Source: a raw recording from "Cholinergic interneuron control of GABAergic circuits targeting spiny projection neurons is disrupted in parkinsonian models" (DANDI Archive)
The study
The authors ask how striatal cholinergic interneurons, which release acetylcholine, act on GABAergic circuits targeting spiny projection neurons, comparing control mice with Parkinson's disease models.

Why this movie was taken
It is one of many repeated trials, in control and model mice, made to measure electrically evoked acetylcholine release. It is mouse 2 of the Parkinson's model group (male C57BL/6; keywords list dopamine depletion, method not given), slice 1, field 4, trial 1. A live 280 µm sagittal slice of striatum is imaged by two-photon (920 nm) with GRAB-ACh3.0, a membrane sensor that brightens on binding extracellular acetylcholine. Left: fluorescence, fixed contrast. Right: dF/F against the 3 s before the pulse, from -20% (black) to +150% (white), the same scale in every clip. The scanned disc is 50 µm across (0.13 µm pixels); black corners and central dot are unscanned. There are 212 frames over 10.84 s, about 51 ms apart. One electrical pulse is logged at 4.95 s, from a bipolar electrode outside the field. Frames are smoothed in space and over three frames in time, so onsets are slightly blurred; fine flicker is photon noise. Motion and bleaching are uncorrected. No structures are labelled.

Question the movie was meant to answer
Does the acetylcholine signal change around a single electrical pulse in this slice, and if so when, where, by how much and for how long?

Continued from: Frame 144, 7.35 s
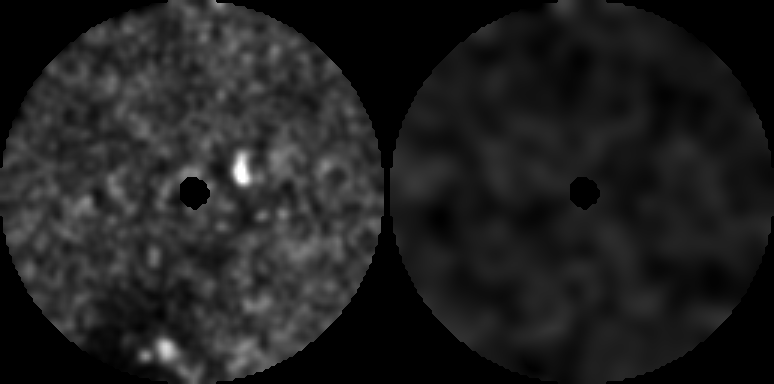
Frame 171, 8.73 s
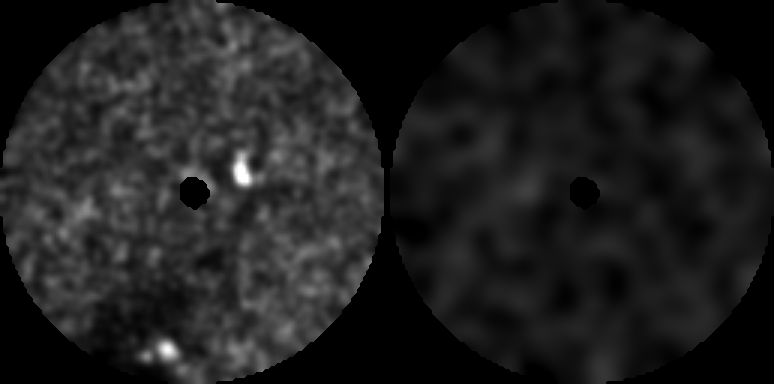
The striatal neuropil stays at rest from 7.35 to 8.73 s, with no second release or late rebound in acetylcholine up to about 3.8 s after the pulse. Small dF/F patches keep appearing and vanishing: the faint bright one left of the centre now is not in the same place at 8.53 s, and the dark one near the upper left edge at 8.01 s is gone by 8.27 s.

The neuropil still sits 4-5% below its pre-pulse level, without recovery. In other slice work, pauses of cholinergic interneurons after a few evoked spikes last roughly 0.6-0.7 s (PMC12187130), so a dip this long does not fit one. It fits the slow fall in fluorescence that was under way from the first frames, most simply bleaching or slight focus drift. A lasting small fall in ambient acetylcholine cannot be excluded, but nothing here requires it.

If these interneurons are firing spontaneously, their release is again too sparse or unsynchronised to lift the sensor signal across the field.

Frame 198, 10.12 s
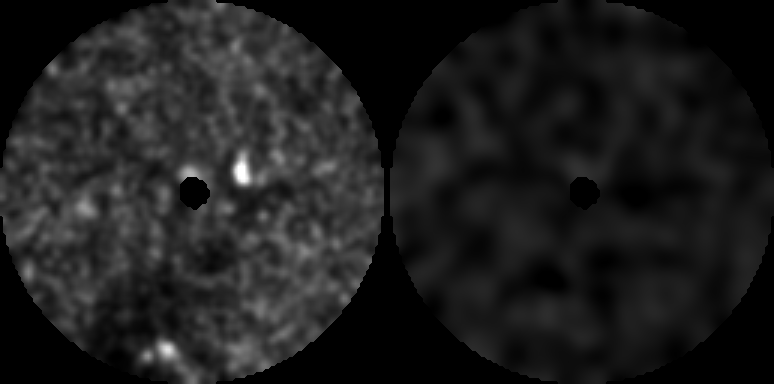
The striatal neuropil shows no release event between 8.73 and 10.12 s, so the axons give no second synchronised acetylcholine release up to about 5.2 s after the pulse. The strongest dF/F patches are again isolated and brief: a bright one at the upper left rim at 9.45 s is gone by 9.66 s, and a dark one below the centre at 9.86 s has lost its shape by 10.12 s.

The field-wide signal has slipped about one more point, to 5-6% below its pre-pulse level. A level that goes on sinking, instead of recovering, further weakens a firing pause as the cause and supports slow bleaching or slight focus drift, though a gradual fall in ambient acetylcholine would look the same.

The long quiet after a response lasting little more than a second suggests that one pulse did not set off continuing synchronised cholinergic activity here. Sparse spontaneous firing could still be going on undetected.

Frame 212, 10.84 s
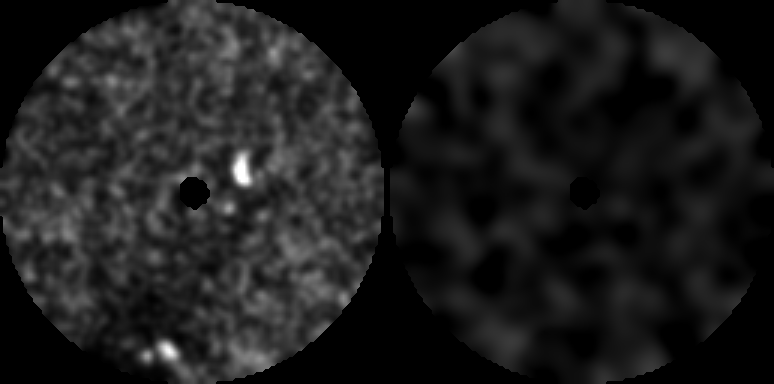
The striatal neuropil stays at rest to the end of the recording, 5.9 s after the pulse, with no further synchronised acetylcholine release. The coarser dF/F mottling at 10.84 s, including a dark area above and right of the centre absent at 10.74 s, is probably noise, since the last frame has no following frame to smooth with. The neuropil ends about 6% below its pre-pulse reference, the end of a slow decline of about 15 points that began at the first frame. The barely responsive spot near the lower edge lost a similar fraction, so bleaching or focus drift explains this better than falling acetylcholine.

In this trial, one pulse raised GRAB-ACh3.0 dF/F across nearly all the neuropil to about 90% on average within some 80 ms. The signal lost half its peak in about 230 ms more, was nearly gone by 1 s and reached its sinking baseline by about 1.5 s. No point-like release site held up, although neuropil below and right of the centre recovered more slowly than that above and to the right. Synchronous axonal release, cut short by acetylcholinesterase and diffusion and blurred by sensor unbinding, would explain this. Whether dopamine depletion changes the size or duration needs control mice and repeated trials.

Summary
Cholinergic interneuron axons branch densely through striatal neuropil and release acetylcholine, which acetylcholinesterase normally clears quickly. GRAB-ACh3.0 reports the resulting balance, slowed by its own binding and unbinding. From 0 to 4.83 s the neuropil showed no release event, only noise-like flicker on a slow, field-wide fall of about 11 points, probably bleaching or focus drift; sparse spontaneous release could have gone undetected.

The pulse at 4.95 s probably recruited many axons together. The sensor signal rose across the field by 4.93 s, with a faint foot at 4.88 s explained by smoothing and scan timing, and peaked near 5.03 s at about 90% dF/F on average. It was falling by 5.09 s, at roughly half its peak by 5.24-5.29 s, 0-15% by 5.65 s, near baseline by 5.96 s and fully settled by about 6.5 s. Clearance of acetylcholine together with sensor unbinding would explain this decay. No second release followed up to 10.84 s, when the neuropil sat about 6% below its pre-pulse reference.

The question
Yes: the acetylcholine signal rises once, time-locked to the pulse within the blur of smoothing. Frames at 4.88-5.03 s show the rise over nearly all the neuropil, sparing the intense spots and weaker in the dim area. The peak averages about 90% dF/F (most neuropil 70-105%) some 80 ms after the pulse; frames at 5.09-5.96 s show half lost about 230 ms later and only a few percent left by 1 s, with rest reached by about 1.5 s. The centre leads the rim in control and model recordings alike, which points to scan timing rather than a release focus. The movie answers clearly for this trial, although exact onset and the true duration of free acetylcholine are blurred. One trial cannot show an effect of the Parkinson's model or whether release is direct or synaptically driven.

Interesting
1. Nearly all the neuropil responded, and no point-like release site lasted, but recovery was uneven: about 340 ms time constant below and right of the centre against about 230-240 ms to the right and upper right. The difference exceeds resting noise, yet the same part of the field is the slowest in several other recordings, so optics or scanning may contribute. Overlapping release from dense varicosities, or acetylcholine spreading between them, could give the broad response. Averaging trials, rotating the field, weaker stimulation and faster line scans could reveal real local differences; tetrodotoxin and glutamate or nicotinic receptor blockers would separate spike-driven, direct and recruited release.

2. The field average decayed roughly exponentially (time constant about 260-280 ms), without a clear slow tail, which suggests brief release. Sensor unbinding alone probably does not set the pace: the same sensor decays with time constants of about 180-300 ms across five recordings from this study, and in other striatal slices acetylcholinesterase inhibition lengthens its signal (PMC13449880). Confidence is moderate. The same inhibition here, with sensor off-kinetics measured separately, would show how much of the decay is clearance.

3. Neuropil fluorescence fell by about 15 points of dF/F over the recording, most steeply in the first seconds before any pulse. A bright spot that barely responds to acetylcholine lost a similar fraction, and control recordings also decline. Bleaching or focus drift is therefore likeliest; a lasting fall in ambient acetylcholine is possible but not needed, and the long low level does not fit a brief firing pause. No-pulse trials, a muscarinic antagonist that blocks the sensor, and cell-attached recordings would distinguish them.

